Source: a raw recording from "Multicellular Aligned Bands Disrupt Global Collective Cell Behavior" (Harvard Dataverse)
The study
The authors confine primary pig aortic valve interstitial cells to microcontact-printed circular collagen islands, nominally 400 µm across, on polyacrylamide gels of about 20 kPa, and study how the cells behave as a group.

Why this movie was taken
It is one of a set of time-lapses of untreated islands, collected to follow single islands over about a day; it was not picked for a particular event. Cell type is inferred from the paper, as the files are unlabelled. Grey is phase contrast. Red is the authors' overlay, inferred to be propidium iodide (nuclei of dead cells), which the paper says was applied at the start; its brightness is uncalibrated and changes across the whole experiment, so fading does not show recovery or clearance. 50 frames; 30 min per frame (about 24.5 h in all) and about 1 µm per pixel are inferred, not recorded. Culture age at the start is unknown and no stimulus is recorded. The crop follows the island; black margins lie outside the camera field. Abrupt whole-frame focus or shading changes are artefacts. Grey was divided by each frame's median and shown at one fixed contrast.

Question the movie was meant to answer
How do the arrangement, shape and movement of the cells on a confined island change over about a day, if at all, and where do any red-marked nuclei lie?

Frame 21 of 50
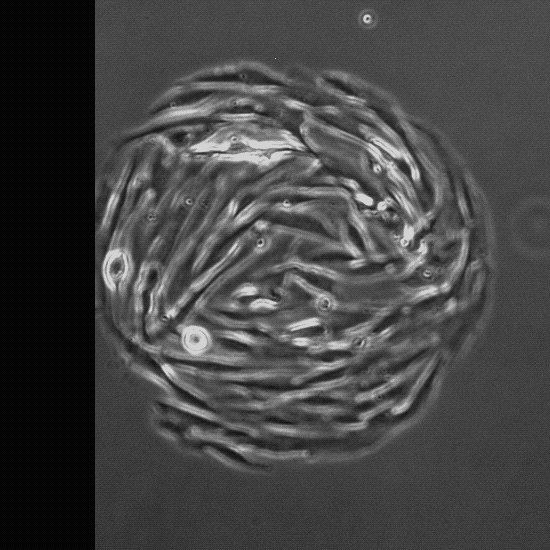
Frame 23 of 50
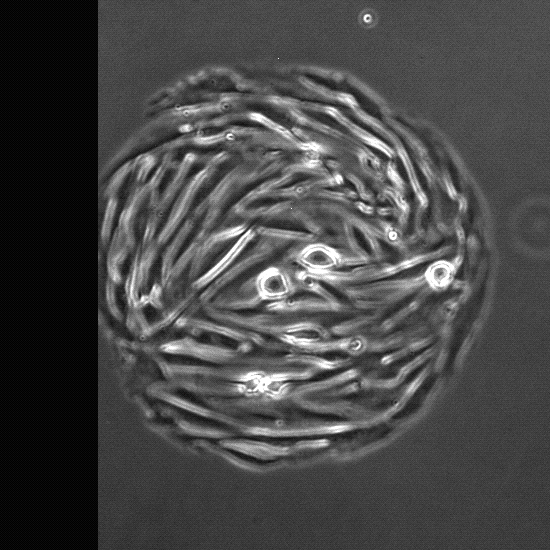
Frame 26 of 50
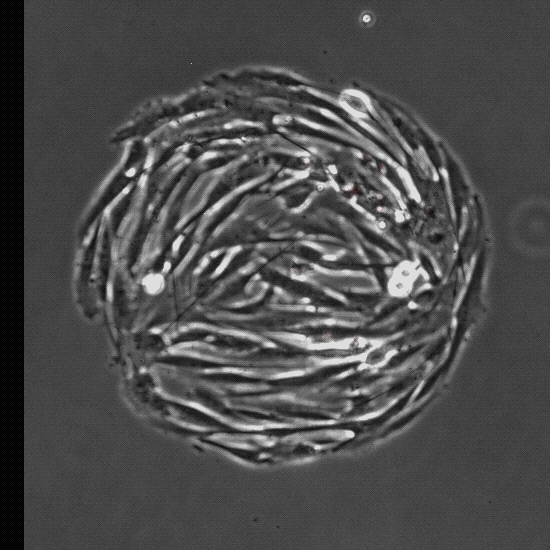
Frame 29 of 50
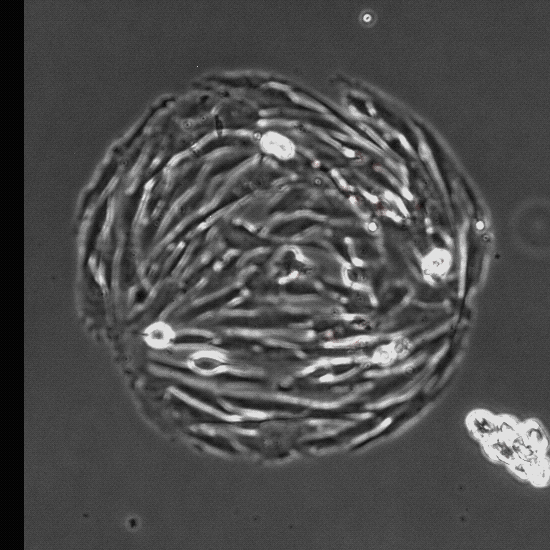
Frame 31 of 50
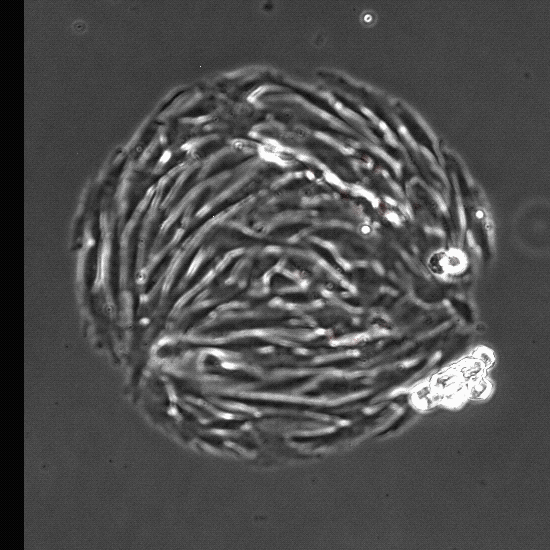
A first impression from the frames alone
A loose sphere glides across a core that appears not to move. The notes do not follow this object. A compact bright sphere appears beside the dead-cell cluster by about frame 19, creeps until about frame 31, then crosses the upper core. By eye from the contact sheets it travels about 140 µm in total, most of it after frame 33, at roughly 15 µm/h with one apparent backward step at frame 43. The path runs along the arches. The marked mid-core nucleus just below stays near its site, and the speck on the gel outside the island stays fixed, so crop drift does not explain the motion. Dead nuclei embedded in the sheet may therefore underreport movement: live core cells could be streaming along their own axes, or moving objects over their upper surface, without the core turning. Object identity between frames is inferred; medium flow is a rival explanation.

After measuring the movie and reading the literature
A small debris ball drifts over crowded cells
On one patch of heart-valve cells, a bright ball about 8 µm wide, probably debris, crept and then travelled about 110 µm in seven hours with one reversal, but what carried it was not identified, and for part of the trip cells beside it appeared to move the other way.

What is missing comes first. No cell carrying this object was identified, its path was not measured against cell axes, and no static-medium or fixed-cell control exists. The cause is therefore inferred.

The object itself is real. One round bright body about 8 µm wide lies beside the upper-right dead-cell cluster from about frame 19 to 33, then crosses the upper core leftward. It moves a net 146 px by frame 47, of which 112 px falls in the last seven inferred hours, about 16 µm/h. The gel speck is steady to 0.6 px, so cropping did not produce the motion. Identity is weakest at frames 19-21, 34-35 and 43. Thirty-minute sampling, clipped brightness and a single focal plane could hide a swap of objects there, could alias texture motion, and hide height.

Two parts of the reading need correcting. The marked mid-core nucleus is not fixed: it shifts about 23 px rightward in frames 42-46, and kymographs show live cells moving. Nor does the sphere report the motion around it. Of 39 strip-windows near the masked sphere, 11 exceed a scrambled null: 9 rightward, 2 leftward with the sphere. The strip below is clearest, rightward at 4-6 px per frame in frames 35-39 while the sphere goes left. Windows overlap and the null is small, so this is descriptive. The sphere's own row never shows above-null motion with it, which counts against simple carriage.

Debris pulled along by successive individual cells remains my preferred account, at about even odds: stop-and-go motion, one reversal, occasional contact with cells, and a second small sphere moving about 12 px the other way. Flow or rolling is the main rival, because a large clump also goes leftward, partly over bare gel, although its steps do not match (n=13).

Long travel was seen in 2 of 5 small spheres followed, on 2 of 4 islands. In island 15-2 a larger sphere shuttles 44 px up, 95 px down and 32 px up; the nearby dead nucleus ranges about 32 px and partly moves with it at the end. On the other two islands spheres move little.

The source paper could not be read; the record does not mention this. The nearest paper opened shows astrocytes dragging corpses; others show bead carriage (34), back-and-forth motion (36) and antiparallel streams (38). What is left is a modest example, and a caution against using dead nuclei or debris as tracers on these islands.

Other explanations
- Medium flow, tilt or rolling, about 0.3. FOR: a large loose clump also goes left, x 452 at f31 to 291 at f50, after about 69 px over bare gel in one step, f29-30 (23); no carrier was found. AGAINST: steps do not match the clump's (Spearman -0.40, n=13, p=0.17), the second small sphere goes the other way, the sphere reverses at f43. These do not exclude flow, since objects may stick and release. Needs a static-medium or fixed-cell control, which the dataset lacks.
- Different spheres linked by eye, about 0.1 for the whole path, at f19-21, f34-35 or f43. Needs finer time sampling.
- Bulk streaming faithfully reported by the sphere, about 0.05: 9 of 11 above-null windows go right.
- Small live cell or cell fragment moving itself, about 0.05, untested.
- Crop drift, excluded (22).

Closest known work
NEAREST OPENED: PMC3312890: astrocyte processes adhere to dead cells and drag them toward the cell body. SAME: non-professional neighbours can move corpses and debris. DIFFERENT: astrocytes, engulfment shown, no confined aligned sheet. LEFT AS NEW: only an example on two valve-cell islands, with the carrier unproven.
- PMC5299216, opened (34): an object bound to a fibroblast's surface is carried toward the nucleus by actin flow. DIFFERENT: coated 1 µm bead, within one cell.
- PMC11923915, opened (36): neural progenitors travel back and forth, with reversals about every two hours. DIFFERENT: cell nuclei, other cells and geometry.
- PMC9120158, opened (38): antiparallel streams in endothelium on microgrooves. DIFFERENT: no debris, no island.
- PMC11285874, not opened, search result only (15): flows in confined aggregates.

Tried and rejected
Disc-template auto-tracking lost the sphere (5). Two centroid scripts crashed (12, 16); the working one is 22. Block-matching PIV gave small mixed vectors, likely aliased, not used (17). Wide-strip shear at y=248, f26-32, read -10 to -12 px/frame but only around the null limit (1.5-1.8 against about 1.6), so not used (29). Sphere's own row: no above-null motion with it (37). Shared stepwise drift with the clump: not found (37), but shared net direction remains. In 15-2, f21-25 had no usable red signal. Not run: measured path-to-cell-axis angle, hand tracking of carrier cells, exhaustive sphere counts. Could not be run: static-medium, fixed-cell and bead controls.

